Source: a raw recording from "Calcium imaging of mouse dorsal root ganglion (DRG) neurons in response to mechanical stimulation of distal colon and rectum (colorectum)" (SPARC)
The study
Colorectum, spinal nerves and T12 to S1 DRGs are kept connected ex vivo in warm Krebs solution. The authors image DRG responses to distension, mucosal shear and chemicals applied to the colorectum, and map the responding neurons.

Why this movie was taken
One of many recordings made to survey colorectal afferents across ganglia; not chosen for its content, so it may be uneventful. S1 DRG, female mouse, 19.7 weeks, zymosan group. VGLUT2 sensory neurons express GCaMP6f (brighter when calcium rises); only a small share serve the colon. Stimulus, read from the file name: fluid flow along the colorectal lining; onset times not recorded. Widefield, 175 frames, 0 to 34.8 s, one in 12 of 2100 kept, so brief events can be missed. Scale not recorded; the record's pixel size and frame rate do not fit this file. Top: fluorescence, reduced in size. Bottom: same field, aligned, each spot's rise over baseline relative to its surroundings (white 4%), lightly smoothed; it hides field-wide changes, and focus shifts, movement or debris can light it up. Rings or crescents there during shifts are probably dust.

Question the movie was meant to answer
Do any neurons in this ganglion change fluorescence during mucosal shear, and if so, where and when?

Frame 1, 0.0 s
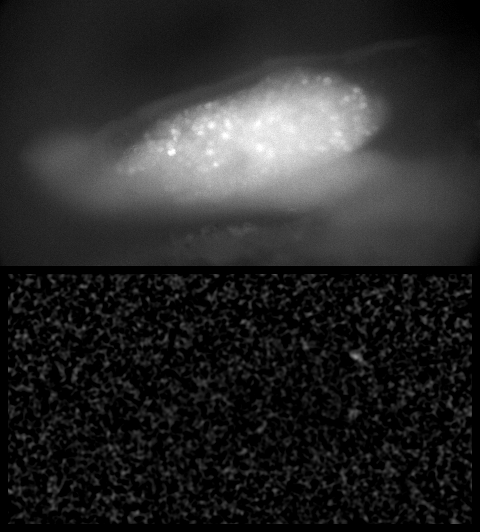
This S1 ganglion holds the cell bodies of sensory neurons. Each sends one axon branch to a peripheral target and another to the spinal cord, so spikes set off in the colorectal wall can travel up the nerve and pass the soma. When spikes invade the soma, voltage-gated calcium channels open and GCaMP6f brightens within a fraction of a second, then fades more slowly as calcium is pumped out or buffered. The experiment asks whether fluid sliding over the mucosa drives any of these neurons. Most S1 neurons serve other targets, such as skin, muscle and other pelvic organs, so a true response should be sparse, confined to single somata.

At the start, the ganglion is largely quiet. Many round somata stand out, most clearly toward its two ends, over a haze from deeper cells and fibres; their differing brightness could reflect reporter expression, depth or resting calcium, so it does not identify active cells. The rise-over-baseline map is mostly noise, except for a weak spot over a cluster of somata near the ganglion's blunt end. One neuron there may have raised calcium, perhaps from ongoing firing, but a slight shift of bright cells could look the same. Because flow onset is unknown, this cannot be tied to shear.

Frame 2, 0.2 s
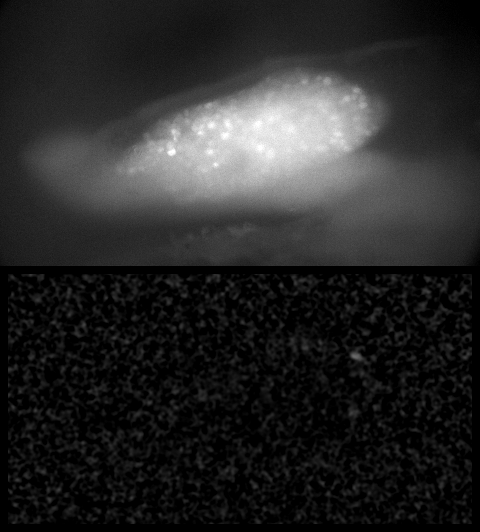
No neuron starts a new calcium rise in this fifth of a second; the ganglion stays quiet. The one candidate, at the cluster of somata near the blunt end, keeps its weak signal in the same place while the random speckle around it rearranges and dims. That persistence makes camera noise an unlikely cause. It fits a neuron whose calcium was already slightly raised when recording began, because GCaMP6f usually takes a few tenths of a second or more to fade in a soma, so two samples this close would look alike. A small, steady displacement of bright cells from their baseline position would persist just as well, so activity is still unproven. A slow decay in that one soma over the coming seconds would favour calcium clearance after earlier spikes; a change shared with its neighbours would favour movement.

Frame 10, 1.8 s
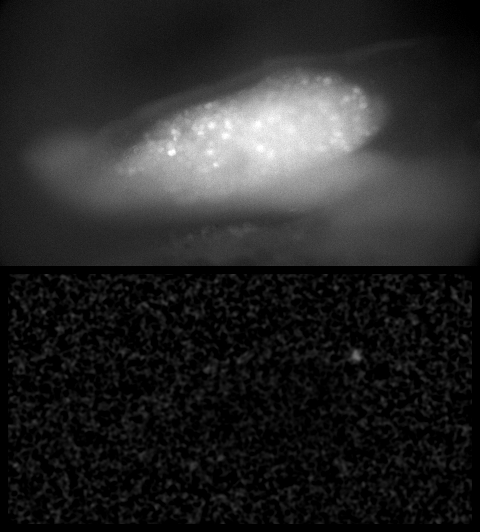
One soma near the blunt end keeps its calcium signal raised for the whole 1.6 s, while no other neuron shows a lasting rise. The signal stays at about the same strength, within its flicker, and settles as a broad spot over a single bright cell body. The slow decay I suggested watching for is not yet measurable. In this kind of preparation GCaMP6f can follow single spikes in DRG somata at up to about 4 per second [PMC6513768], so one short burst would usually have faded noticeably by now. Either spikes keep renewing the calcium, or a large earlier load is being cleared so slowly that 1.6 s cannot show it. A steadily high resting calcium is another possibility.

The fainter patches elsewhere in that end of the ganglion have sunk into the noise while this soma stays lit, which makes shared tissue movement a weaker explanation, though a small local focus change could still contribute. Because the signal was present from the first frame, it may be spontaneous activity, and nothing here links it to shear.

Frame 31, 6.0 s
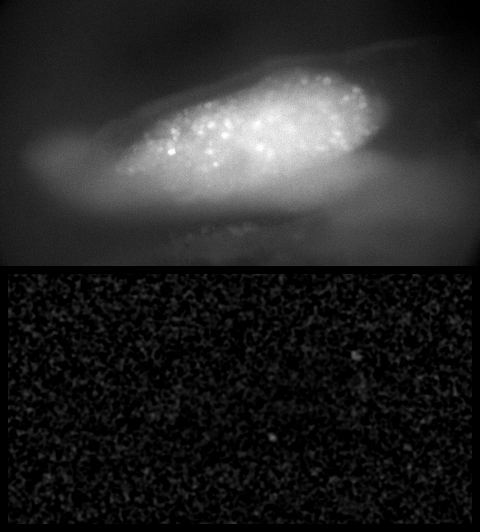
The candidate soma near the blunt end is slowly losing its calcium signal. It stays in place over the same bright cell body and by 6 s has sunk by roughly a quarter since 1.8 s, gradually and without any sudden rise. A single earlier burst should have cleared much faster, so a large calcium load being pumped out slowly, or firing at a gently falling rate, fits better. A slow local focus drift could also produce part of the decline.

A compact, weak spot lights near the ganglion's lower margin, toward the tapered half, from about 3.8 to 5.2 s. It holds one position and fades, so a neuron there may have fired briefly. Another compact spot appears in the central, lower part of the ganglion at 5.6 to 6.0 s, but it does not sit clearly on a resolved soma. It was not there at 5.2 s, though a similar brief spot lit a little nearer the blunt end at 4.6 s. Deep neurons firing a few spikes are possible, but drifting debris or noise could do the same. These weak signals come one after another rather than as a group, so there is still no sign of a shear response.

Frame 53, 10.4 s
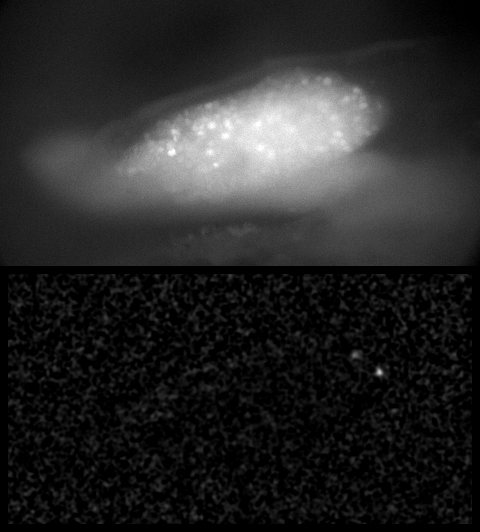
A second neuron at the edge of the blunt end probably begins firing, the clearest calcium rise so far. Its soma shows nothing above noise at 7.4 s, appears by 8.2 s, is brightest at about 8.6 s, loses half its signal by 9.4 s, reaches a low near 9.8 s and brightens again by 10.4 s. The signal stays on one small cell body that now stands out more in the raw fluorescence. This fits separate bursts of spikes, each admitting calcium that is largely cleared within about a second. The earlier candidate beside it keeps sinking slowly but also dips slightly near 9.8 s, when somata at both ends lose a little sharpness, so a small focus change may add to the flicker. It is far too small to create the edge cell's rise, because neighbouring somata barely change.

The central spot vanished by 6.8 s, returned in the same place and at similar strength at 7.2 to 7.4 s, then faded. That makes drifting debris less likely and a sporadically firing deep cell more so. One clear new cell fits a sparse shear response, yet without a flow onset, spontaneous firing fits equally well.

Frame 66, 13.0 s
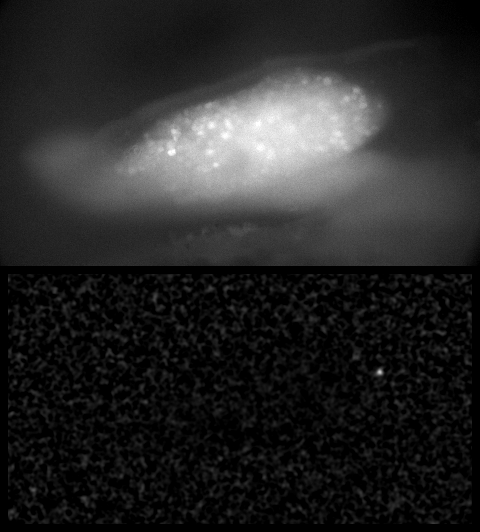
The neuron at the edge of the blunt end keeps firing, or at least keeps its calcium raised, while its neighbour continues a slow decline. The edge soma stays lit through 11.2 s, drops to under half its 10.4 s level near 11.8 s, recovers by 12.4 s and is bright again at 13.0 s. Calcium entry has therefore probably been renewed repeatedly since about 8 s, because one burst would be expected to fade steadily rather than rebound.

The earlier candidate has lost more than half its signal since the recording began and is close to noise by 13.0 s. Its fall has been gradual throughout, with no sudden stop, so slow clearance of an older calcium load fits better than firing that has just ended. Because the two signals behave so differently, whole-ganglion movement is a poor explanation for both. The edge cell's dip near 11.8 s comes while nearby somata stay equally sharp, so it probably reflects a real pause; only the one near 9.8 s could partly be focus.

No other neuron clearly joins in. One persistently active cell could be a shear-sensitive afferent or a spontaneously firing one.

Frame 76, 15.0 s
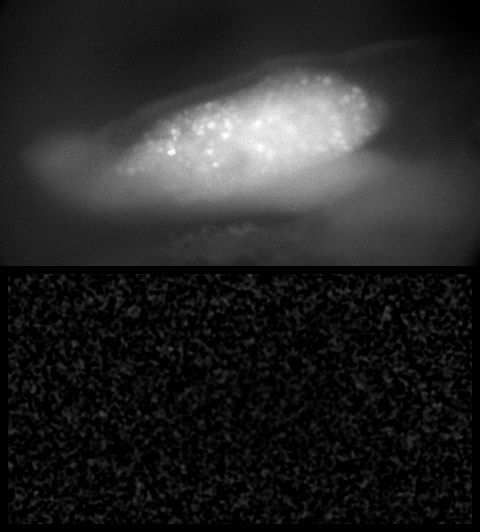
The edge neuron's active period ends, and calcium in its soma falls most of the way back. Its signal peaks near 13.4 s, is still strong at 13.6 s, is about half gone by 14.0 s and is lost on the rise map by 15.0 s. In the raw fluorescence the cell body keeps roughly a quarter of its rise above the level before 8 s, so a slow calcium tail or some low-rate firing may remain. Firing probably slowed sharply around 13.6 s, so pumps and buffers cleared calcium with little new entry. Somata there soften only slightly, too little to explain the fall.

The earlier candidate shows no renewed activity. A faint, compact spot at the lower margin, toward the tapered half, rises at 13.0 s, peaks at 13.4 s and fades by about 14.0 s. It sits exactly where a similar spot lit at 4 to 5 s, so one small neuron firing a brief burst is now more likely than noise. Its peak coincides with the edge cell's, which could be chance or a shared drive.

About six seconds of fluctuating activity in the edge neuron could reflect a bout of shear or spontaneous firing; without flow times, neither is favoured.

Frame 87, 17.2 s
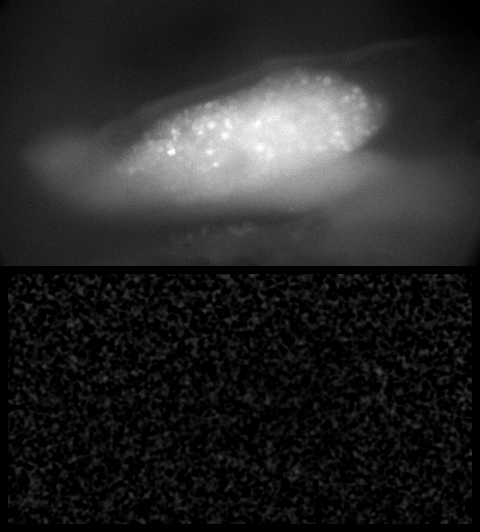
The ganglion is mostly quiet again, but the edge neuron may be starting to flicker. Its calcium signal stays at the map's floor through 16.0 s, shows a marginal rise at 16.2 to 16.4 s, falls back by 16.8 s, and a faint trace reappears at 17.2 s. Both rises only just exceed the noise, yet they fall on the same cell body, and the somata nearby are no crisper than at 15.0 s, so a return toward focus is a poor explanation. A few scattered spikes would fit. A compact rise that builds there would point to renewed firing. The lower-margin site also shows the first hint of a signal at 17.2 s.

A brief small spot appears near the ganglion's upper margin, between the bright somata of the tapered end and the central haze. It is hinted at by 15.4 s, clearest at 15.8 to 16.0 s and gone by about 16.6 s. One neuron could have fired a short burst, but no resolved soma clearly brightens in the raw fluorescence and the spot does not recur here. Noise or slight movement is at least as likely. No sustained or grouped recruitment suggests a shear response here.

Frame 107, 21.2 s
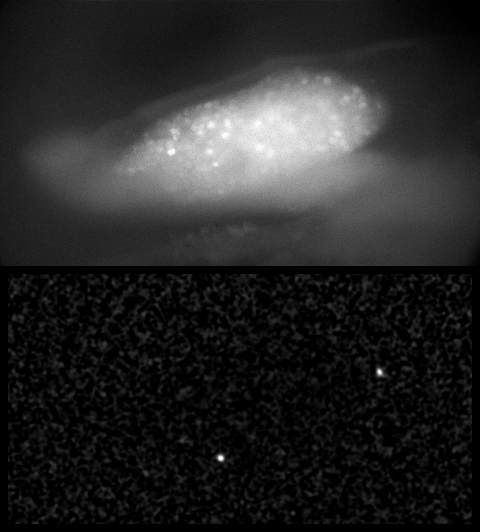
Two widely separated neurons now fire in overlapping bouts, the strongest activity so far. The cell near the ganglion's lower margin, toward the tapered half, turns on at about 17.4 s, weakens at 18.4 to 18.6 s, then climbs to its brightest near 21.2 s, when a faint small cell body shows there in the raw fluorescence. It is the same spot that lit briefly at 4 to 5 s and 13.4 s. The edge neuron's trace at 17.2 s grows into a compact signal that peaks at 17.4 s and is gone by 18.0 s, a brief burst of its own. Its longer bout begins at 18.8 to 19.2 s and is also brightest near 21.2 to 21.4 s.

Signals that hold and build for two to three seconds probably mean repeated spikes admit calcium faster than it is cleared. Neighbouring somata stay dark and equally crisp, so movement or refocusing is unlikely.

Shared drive from shear could explain the near-coincident starts at 17.4 s and the common peak. But the edge cell dropped out while the other kept going, and it had an earlier long bout largely alone, so coincidental spontaneous firing remains possible.

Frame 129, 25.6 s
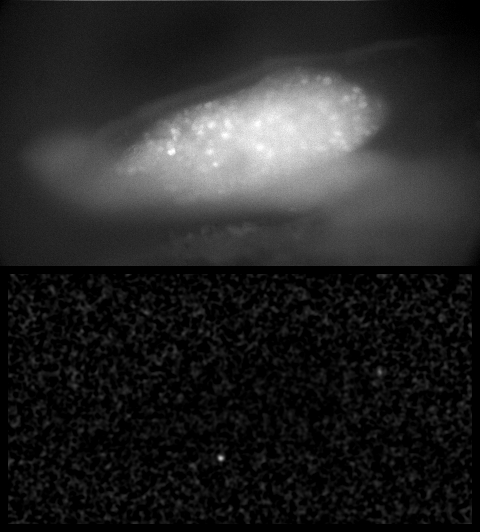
The two active neurons leave their shared bout in different ways. The edge neuron at the blunt end keeps its calcium high through 24.8 s, then loses more than half of it by 25.6 s, so its firing probably stopped or slowed abruptly and calcium was cleared. The lower-margin neuron stays strong until about 23.4 s, then weakens gradually but is still clearly lit at 25.6 s. A decline that slow outlasts the expected clearance after one burst, so this cell probably keeps firing at a falling rate, as an adapting afferent would, though slow calcium clearance could contribute.

The edge cell's bout lasted about six seconds, much like its first, and also ended steeply. This could reflect a repeated stimulus or an intrinsic bursting rhythm. During that first bout the lower-margin cell gave only a brief signal near 13.4 s, so any drive shared by both acts on them very unequally. No further neuron is clearly recruited.

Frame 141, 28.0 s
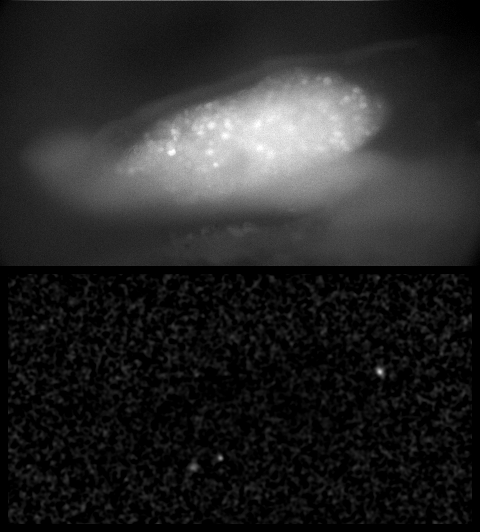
The edge neuron at the blunt end starts a third bout, and a third cell has probably begun to respond. Calcium in the edge soma keeps falling to a low at 26.2 s, rises again from 26.4 s, and is strong from 27.2 to 28.0 s, when its cell body again stands out in the raw fluorescence. A fast rise that keeps building fits renewed, repeated spiking. This pause lasted only about a second, against some five seconds before, which weakens the idea of a regular intrinsic rhythm.

Beside the lower-margin neuron, toward the tapered end, a broader, dimmer signal emerges by 26.0 to 26.4 s, wavers, and is clearer again at 28.0 s. It persists in one place without a resolved soma, so it is probably a deeper neuron blurred by overlying tissue. The ganglion shifts slightly and somata at both ends sharpen a little from about 27.6 s, which may help that last brightening but not the earlier onset. The lower-margin neuron itself dims to about half its 25.6 s level by 26.6 s, then partly recovers and holds, suggesting low-rate firing rather than simple clearance. Three active cells could reflect shear, but their staggered onsets do not establish a shared stimulus.

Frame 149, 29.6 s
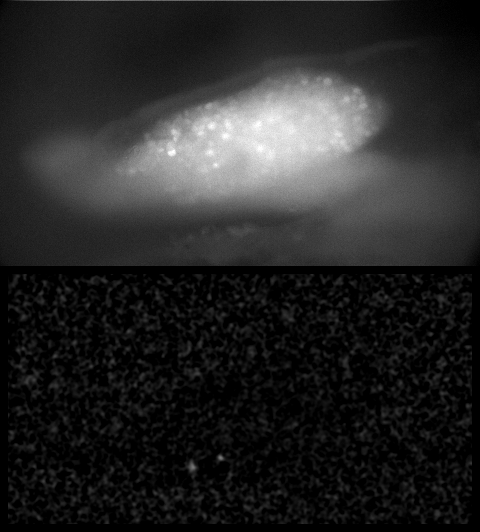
The edge neuron at the blunt end stops firing or slows sharply, and calcium drains from its soma. Its signal is still strong at 28.2 s, dims through 28.6 and 28.8 s, and is close to noise by 29.4 s. It halves in well under a second, much as it did at the end of the two earlier bouts, which is what clearance by the same pumps and buffers should produce each time. The third bout lasted only about two to three seconds, so bout length varies as well as the pauses.

The lower-margin neuron briefly brightens, peaking at 28.8 s before dimming by 29.6 s, consistent with a few extra spikes on top of its low-rate firing. Its broad neighbour does the reverse, losing half its signal by 28.8 s and recovering by 29.6 s. Somata at both ends, which had sharpened slightly near 28 s, soften again by about 29 s, so a small focus shift that favours one depth over the other could contribute to these opposite changes, and the presumed deeper neuron's dip is less certain. Recruitment does not spread, and shear remains unproven as the cause.

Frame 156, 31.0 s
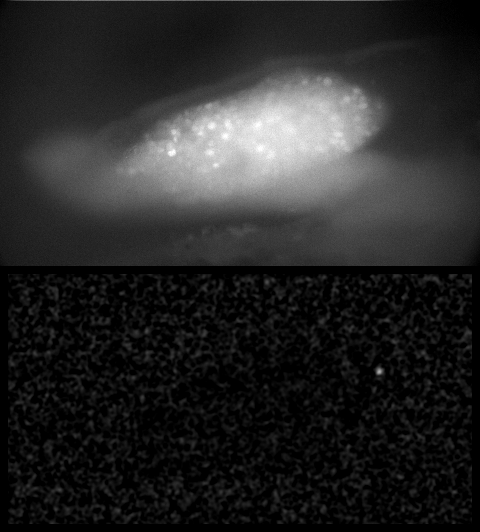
The edge neuron at the blunt end probably starts a fourth bout, while both lower-margin signals run out. Calcium in the edge soma is low through 30.2 s, appears faintly at 30.4 s and is strong by 31.0 s, when that cell body stands out again in the raw fluorescence. A rise over about half a second fits renewed spiking, and the pause again lasted only about a second. Somata around it are no sharper at 31.0 s than at 29.6 s, so refocusing does not explain the return.

The lower-margin neuron, already falling since 28.8 s, keeps fading through 30.0 s and is near noise by 30.6 s. Its broad neighbour is bright at 29.8 s, then drops within half a second and is near noise by 30.4 s. The two endings overlap but follow different courses. With focus steady at both ends of the ganglion, the simplest reading is that each cell stopped firing, or slowed, and cleared its calcium. Why they end so close together is not clear; a shared drive ending is possible, but the edge cell does the opposite at that moment. Shear remains an untested cause.

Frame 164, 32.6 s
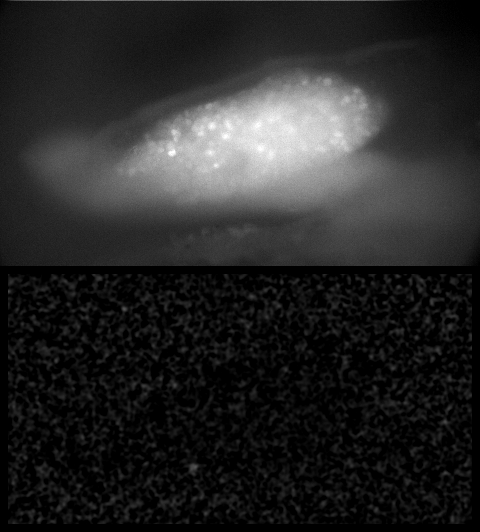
A neuron in the central, lower part of the ganglion probably fires a brief burst as the edge neuron's fourth bout ends. The central signal appears at 31.2 s, peaks near 31.4 to 31.6 s, then fades in place through 31.8 and 32.0 s and is gone by about 32.4 s. A quick rise followed by slower clearance fits a few spikes better than noise or drifting debris. No resolved soma lies there, so the cell may be deep. It lies at the same spot as the brief signals near 6 and 7 s, so one sporadically firing cell is the likeliest source of all three.

Calcium in the edge soma is still high at 31.2 s, is down by more than a third at 31.6 s and reaches a faint trace by 32.0 to 32.4 s. This bout lasted little more than a second, and its fade takes about as long as before. A weak, broad signal returns at the lower margin by 32.4 s, in the place of the broad neighbour rather than of the compact neuron. Sharpness has not changed, so renewed low-rate firing in that presumed deeper cell fits better than refocusing. These offset timings show no common onset that would point to shear.

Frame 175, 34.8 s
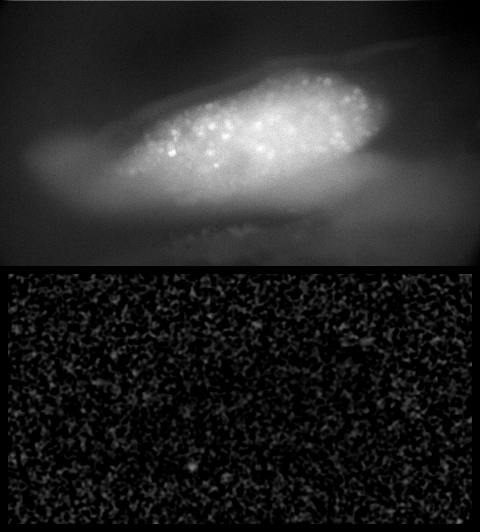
A neuron in the central, lower part of the ganglion probably fires a second brief burst, and the broad signal at the lower margin strengthens as the recording ends. The central signal is barely there at 33.0 s, clear by 33.4 s, brightest at 34.0 s, dimmer at 34.4 s and close to noise by 34.8 s. This rise and fade within about two seconds resembles the burst near 31.6 s at the same spot, so one sporadically firing, perhaps deep, cell is now more plausible.

The broad signal dips at 33.0 s, recovers by 33.4 s and is clearest at 34.8 s, at the site of the broad neighbour; the compact lower-margin neuron stays silent. It outlasts the central signal, so a shared focus change explains the pair poorly; renewed low-rate firing fits better. The edge neuron shows at most a faint, brief rise near 34.2 s.

Overall, a few neurons probably changed calcium, mostly after 8 s, with the edge cell and lower-margin cell the strongest candidates. Their staggered, recurring bouts without known flow times cannot separate shear responses from spontaneous activity, or show that these cells serve the colon.

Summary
Sensory neurons of the S1 ganglion carry spikes from peripheral targets toward the spinal cord. Spikes invading a soma admit calcium, and GCaMP6f brightens. Most somata stayed quiet. One near the blunt end was bright at 0 s and faded slowly and steadily, as if clearing an older calcium load. A neuron at the blunt edge probably fired in four bouts: about 8 to 14 s with dips, 19 to 25.4 s, 26.6 to 29 s and 30.4 to 32 s, plus a brief burst at 17.4 s. Between bouts it did not return fully to its level before 8 s. A lower-margin neuron flickered at 4 to 5 s and 13.4 s, then was active from about 17.4 to 30.4 s, brightest near 21.2 s and declining slowly. A broader signal beside it, probably a deeper cell, was present from about 26 to 30 s and again from 32 s to the end. Brief central signals near 5.8, 7.2, 31.6 and 34.0 s, all at one spot, suggest sporadic bursts. Focus changes were small and do not explain the main rises.

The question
The movie answers this partly. Yes, a few neurons probably change fluorescence during the recording. The edge neuron is the clearest: it is lit at 10.4 s, when its cell body also stands out in the raw fluorescence, and bright again at 21.2, 28.0 and 31.0 s. The lower-margin neuron is next, strongest at 21.2 s and still lit at 29.6 s beside its broad neighbour. At 15.0 s almost nothing is active, so these signals come and go. Whether shear drives them is not answered: flow times are unknown, onsets are staggered, and no test shows that these cells serve the colon. Other recordings of this ganglion lean toward ongoing activity: the edge and central sites also light up in one labelled as probable distension and in a second shear recording. Earlier work found no S1 colorectal afferents responding to both stimuli [PMC6513768].

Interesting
1. The edge neuron's later bouts shorten from about six seconds to little more than one, while onset intervals fall from about 11 to 4 s. Sharpness stays steady around the last pause and bout, so focus is not chopping it. Its excitability or drive may be changing. Confidence is moderate for the pattern, low for the cause. All 2100 frames, a flow-timing record and longer no-flow controls would test this. Blocking nerve conduction would show whether the spikes arise outside the ganglion; lidocaine on the nerve has been used this way to silence spontaneous firing in DRG imaging [PMC11017743].

2. The lower-margin neuron sustains its signal for over ten seconds with a slow decline, unlike the edge cell, whose signal halves in well under a second after each long bout. It could be a different afferent type, or could clear calcium more slowly. Confidence is moderate for the difference, low for its cause. Simultaneous spike recording, repeated flow steps and retrograde tracing from the colon would help.

3. The slowly fading blunt-end soma may hold calcium for tens of seconds. In the probable distension recording from the same layer it switches on within about a second, then fades just as slowly while its neighbours stay steady. Prolonged firing or unusually slow clearance could explain this. Confidence is moderate that it is a real neuronal signal, low for the cause. Simultaneous spike recording and a calcium-insensitive marker would separate these from bleaching or focus drift.

